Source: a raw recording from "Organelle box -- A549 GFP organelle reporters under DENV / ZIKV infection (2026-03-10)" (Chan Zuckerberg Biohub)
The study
Live A549 human lung adenocarcinoma cells, each well carrying one GFP-tagged organelle marker, were imaged in 3D every 6 h on a spinning-disk confocal in two uninfected wells, a dengue-infected well and a Zika-infected well.

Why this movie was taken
It is one of 16 fields from dengue well C2 with the H2BC21 marker, in a collection allowing organelles and cell shape to be compared across conditions. It was not chosen for what it shows and may be uneventful. Left: GFP-H2BC21 (chromatin), a maximum projection that may not span the whole cell depth, gamma 0.7, fixed contrast; the brightest parts can saturate. Right: label-free phase, one plane, reconstructed from brightfield. Four frames, at 0, 6, 12 and 18 h after the first; 0.353 µm per pixel. Filming began a few hours after virus was added; the exact delay and dose are not given. No channel shows which cells are infected. Cells can move, divide or detach unseen between frames. Bleaching, drift and focus are uncorrected. Fields of one well may overlap and are not independent replicates.

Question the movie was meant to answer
What, if anything, changes in the nuclei, chromatin signal, cell number and cell shape over 18 h in a dengue-exposed well, and could imaging alone account for it?

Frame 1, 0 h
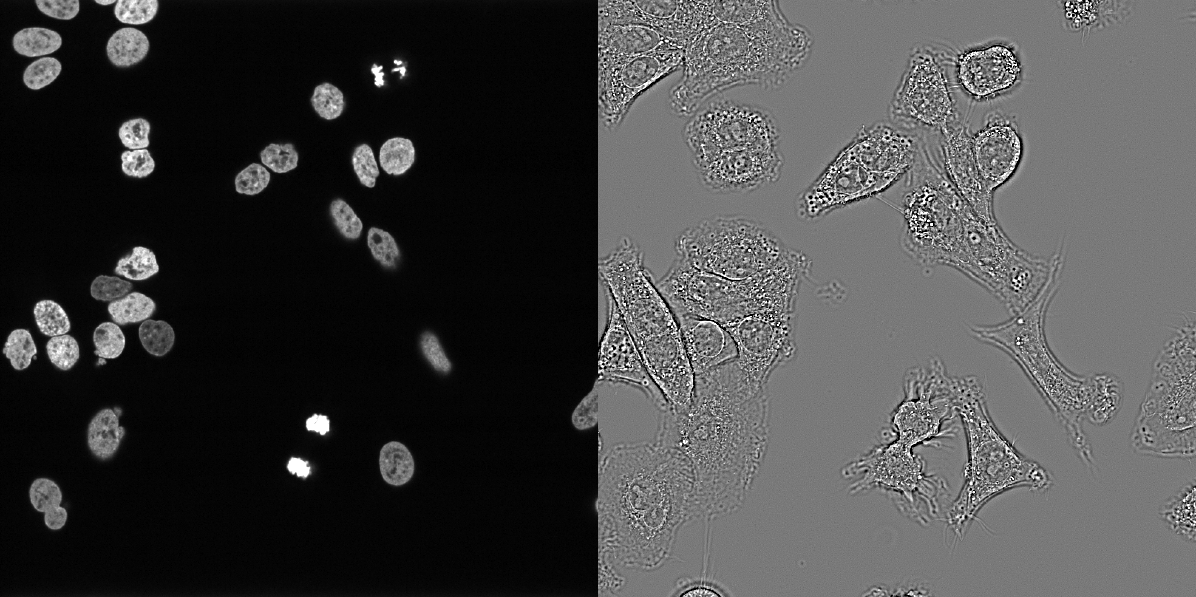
These A549 cells are an epithelial lung cancer line that spreads on the substrate, migrates and divides about once a day. GFP-H2BC21 is built into nucleosomes, so its signal reports DNA packing as well as how much tagged histone each cell makes. Dengue virus copies its RNA on ER membranes in the cytoplasm, so any nuclear effect would be indirect or come from viral proteins that enter the nucleus. In other work, capsid and NS5 do so, and capsid binds core histones including H2B [PMC3164731]. The series asks whether chromatin, proliferation or attachment shifts as infection could progress.

At this point the population is attached and cycling. Most nuclei are smooth interphase ovals with H2B-poor holes, largely nucleoli, inside spread, sparsely packed cells. One rounded cell holds two condensed chromatin sets about 8 µm apart, consistent with anaphase. The sets are ragged, and one is split into pieces with an arm pointing back toward its sister, so some chromosomes may be lagging. Another pair of condensed sets lies in two daughters with a narrow waist between them and retraction fibres, so that cell is in late division. Other close nuclear pairs are probably recent sisters or binucleate cells.

Several nuclei carry buds or micronucleus-like fragments, and two are much dimmer than their neighbours. Chromosomal instability and uneven expression could explain both, and with only hours of exposure and no infection marker, this is a baseline that cannot be assigned to dengue.

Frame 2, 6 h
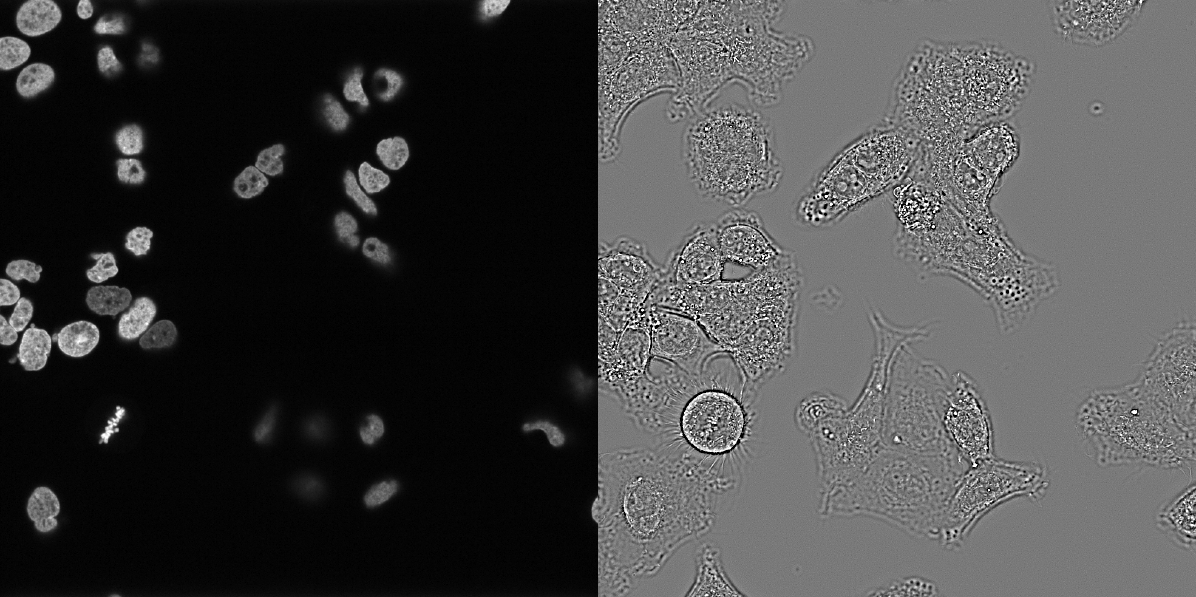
The population keeps cycling. Both divisions seen earlier have resolved: the condensed chromatin sets are gone and those areas now hold flattened cells with interphase nuclei, so their daughters probably decondensed and respread. One nucleus at the anaphase site is a crescent around a pocket, perhaps shaped by uneven reassembly or by an indentation beside the centrosome. A new cell has rounded up on retraction fibres with its chromosomes aligned edge-on in a metaphase plate about 13 µm long; it is probably the budded nucleus that lay there before, which would mean that abnormality did not block mitotic entry.

Three more divisions probably passed unseen. A bright nucleus in the crowded group, a round one in the central island and a large one in the lower triangular cell have each been replaced by two smaller nuclei. In the last case one nucleus of about 170 µm² gives way to two of about 90 and 105 µm², in two compact cells that occupy the old cell's place. Visible nuclei rise from roughly 33 to 40, though border traffic contributes.

Two close pairs persist, either as binucleate cells or as sisters still pressed together. The two dim nuclei persist too, favouring stable expression differences. Other nuclei are faint but also blurred, while the crowded group stays sharp, so focus or sampled depth can explain that dimming. No dengue effect is evident.

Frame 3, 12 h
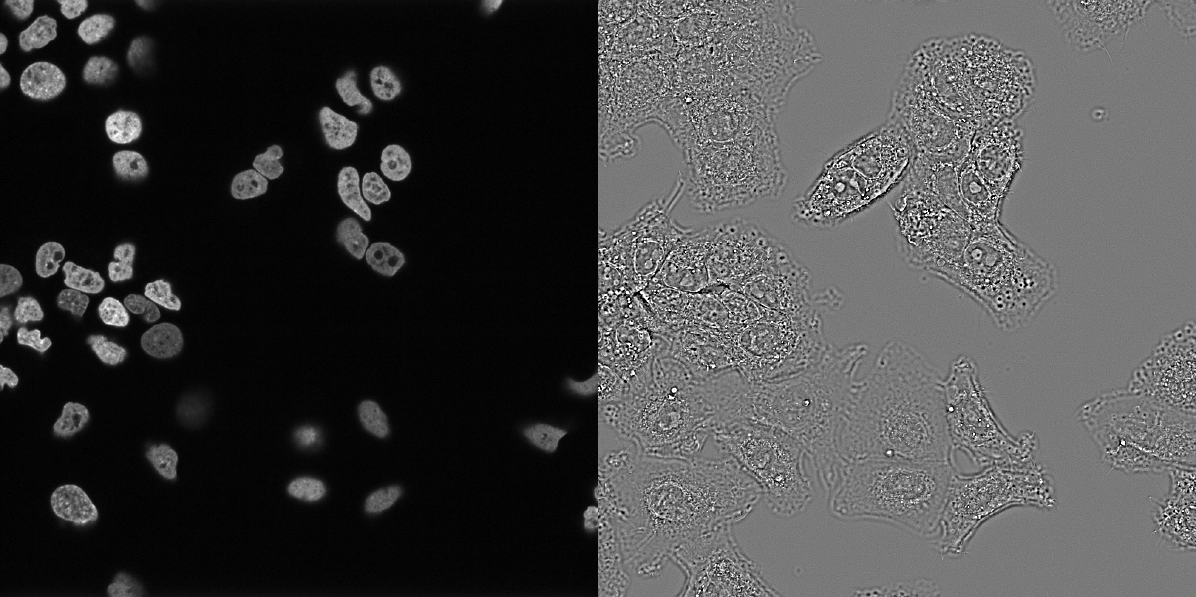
The population keeps proliferating, and the metaphase cell from 6 h has evidently completed division: its plate and rounded body are gone, and two flattened cells with decondensed nuclei of similar brightness occupy the site, probably its daughters. In the crowded group several large nuclei have given way to more numerous, smaller and often lobed ones. One large dim nucleus is replaced by two smaller dim ones, one bilobed, suggesting an unseen division that passed low tagged-histone expression to both daughters. Visible nuclei rise from about 40 to 48, partly through border entry.

The neighbouring cells spread and close gaps, while the central island keeps its ten nuclei with no sign of loss. Its nuclei, and several lower ones, now look sharper and brighter, supporting focus as the cause of their earlier dimming. The crescent-shaped nucleus at the old anaphase site is now an oval with H2B-poor holes, so that shape did not last. The close pair above the crowded group has moved from about 11 to 14 µm apart, and a short refractile border now lies between its nuclei, favouring two sister cells over one binucleate cell. The budded nucleus near the lower edge now appears as a single oval, through reshaping or rotation. No chromatin is condensed in mitosis or collapsed as in apoptosis. One mitosis-free snapshot cannot show arrest, and nothing here points to dengue.

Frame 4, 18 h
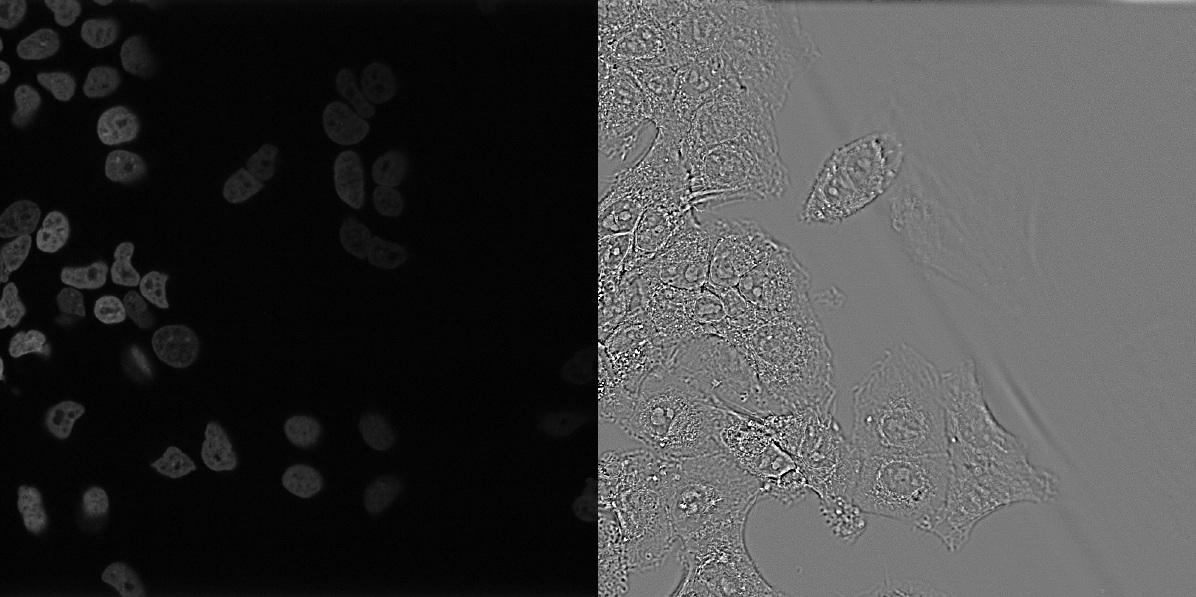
The cells stay in place, while the apparent loss of chromatin and of whole cells is best explained optically. The central island and right-hand cells largely vanish from phase, yet all ten island nuclei and the right-hand ones remain in their earlier arrangement, arguing against detachment. H2BC21 dims about four-fold at the crowded side of the field and roughly seven- to twenty-fold toward the side where phase is lost, without chromatin collapse. That gradient, beside a diagonal boundary in phase, suggests a disturbed light path, perhaps a bubble or liquid edge. Other fields of this well dim seven- to eight-fold over the same interval, whereas the uninfected and Zika fields compared lose little or nothing, so routine bleaching is an unlikely main cause.

No cell is clearly in mitosis. In the crowded group one nucleus below a dim interphase nucleus shows a bright band inside a diffuse oval, but no rounded cell surrounds it and the band is no brighter than nearby interphase chromatin, so it is probably a tilted or folded interphase nucleus. Division may still have continued unseen: near the upper border one large nucleus is replaced by two of roughly 60% its area, and their combined signal falls about as much as that of a neighbouring undivided pair. Visible nuclei remain near 48, and several, including island nuclei, look rounder or larger, perhaps from interphase growth, though sampling could contribute. Lower cells have extended and compacted with a knobbly protrusion, while nearby nuclei remain interphase, favouring motility or retraction over death.

No dengue effect can be assigned, and intensities here cannot measure histone loss.

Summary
These A549 cells divide, respread and remain attached over 18 h, while H2BC21 incorporated into nucleosomes reports chromatin packing. At 0 h one cell is in a ragged anaphase and another is finishing division. By 6 h both sites hold flattened cells with decondensed nuclei, another cell has rounded up around a metaphase plate, and three other nuclei have each been replaced by two smaller ones, so more divisions probably passed unseen. By 12 h two interphase cells occupy the metaphase cell's place. Visible nuclei rise from roughly 33 to 40 to 48, compatible with about one division per day, though border traffic contributes. Cells spread, close gaps and crowd, and many nuclei in the dense group become smaller or lobed.

At 18 h the count stays near 48, no chromatin has collapsed, and the lower cells have reshaped. No mitosis is evident: a bright band in one nucleus of the crowded group has no rounded cell around it and is probably a tilted or folded interphase nucleus. One large nucleus near the upper border is replaced by two smaller ones, a possible further division. Right-hand cells fade from phase, but their dimmed nuclei remain in place.

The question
Partly answered. Proliferation and respreading are clear from 0 to 12 h, and cell shapes change through division, crowding and motility. No frame shows widespread death or detachment.

Imaging could account for the 18 h loss: H2BC21 dims about four-fold at one side and roughly seven- to twenty-fold toward the side where phase contrast disappears, while nuclear arrangement is preserved. Two other fields of this well dim seven- to eight-fold in the same interval, one with phase largely intact and its nuclei blurred, while two uninfected fields and one Zika field change by no more than about 1.2-fold. A fault affecting this well's light path, such as an immersion gap, bubble or focus failure, is probable. Routine bleaching is unlikely to be the main cause, because the other wells do not show it. The fault coincides with the only dengue well, so these intensities cannot test for histone loss. Focus explains much of the 6 h blur, since those nuclei sharpen at 12 h.

The movie cannot isolate a dengue effect, because it has no infection marker. The two uninfected fields also contain mitoses, close nuclear pairs, lobed nuclei and dim nuclei, and their segmented nuclei rise about 1.5-fold over 18 h, so nothing here clearly departs from that baseline. The 18 h count plateau does not establish arrest, and another field of the same well has a rounded cell with condensed chromosomes at that time.

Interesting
1. A thick, elongated body retains two adjacent nuclei in all four frames and apparently did not divide. It could be a binucleate cell after failed cytokinesis or fusion, but a refractile line crosses between the nuclei, so two tightly apposed sister cells are at least as likely (low confidence either way). Membrane labelling, DNA content and frequent imaging would test this, with uninfected wells giving the baseline rate.

2. The budded nucleus at 0 h probably became the 6 h metaphase plate, and its likely daughters at 12 h show no obvious fragment. The bud may have rejoined the chromosomes or been a nuclear lobe (low to moderate confidence, because lineage is inferred). In one study of cultured cells, about 29% of micronuclei rejoined a main nucleus at division [PMC6051344]. Imaging every few minutes with lamin and centromere markers would distinguish these.

3. The central island keeps ten nuclei from 6 to 18 h, while nuclei in the crowded group increase between 6 and 12 h. At least one island cell, and probably two, divided by 6 h, so the island may be partly synchronised after recent divisions or cycling slowly, but chance and border entry into the crowded group are strong alternatives (low confidence). FUCCI tracking across many fields, with dengue NS3 or envelope staining afterwards, would test cycle phase and any link to infection.

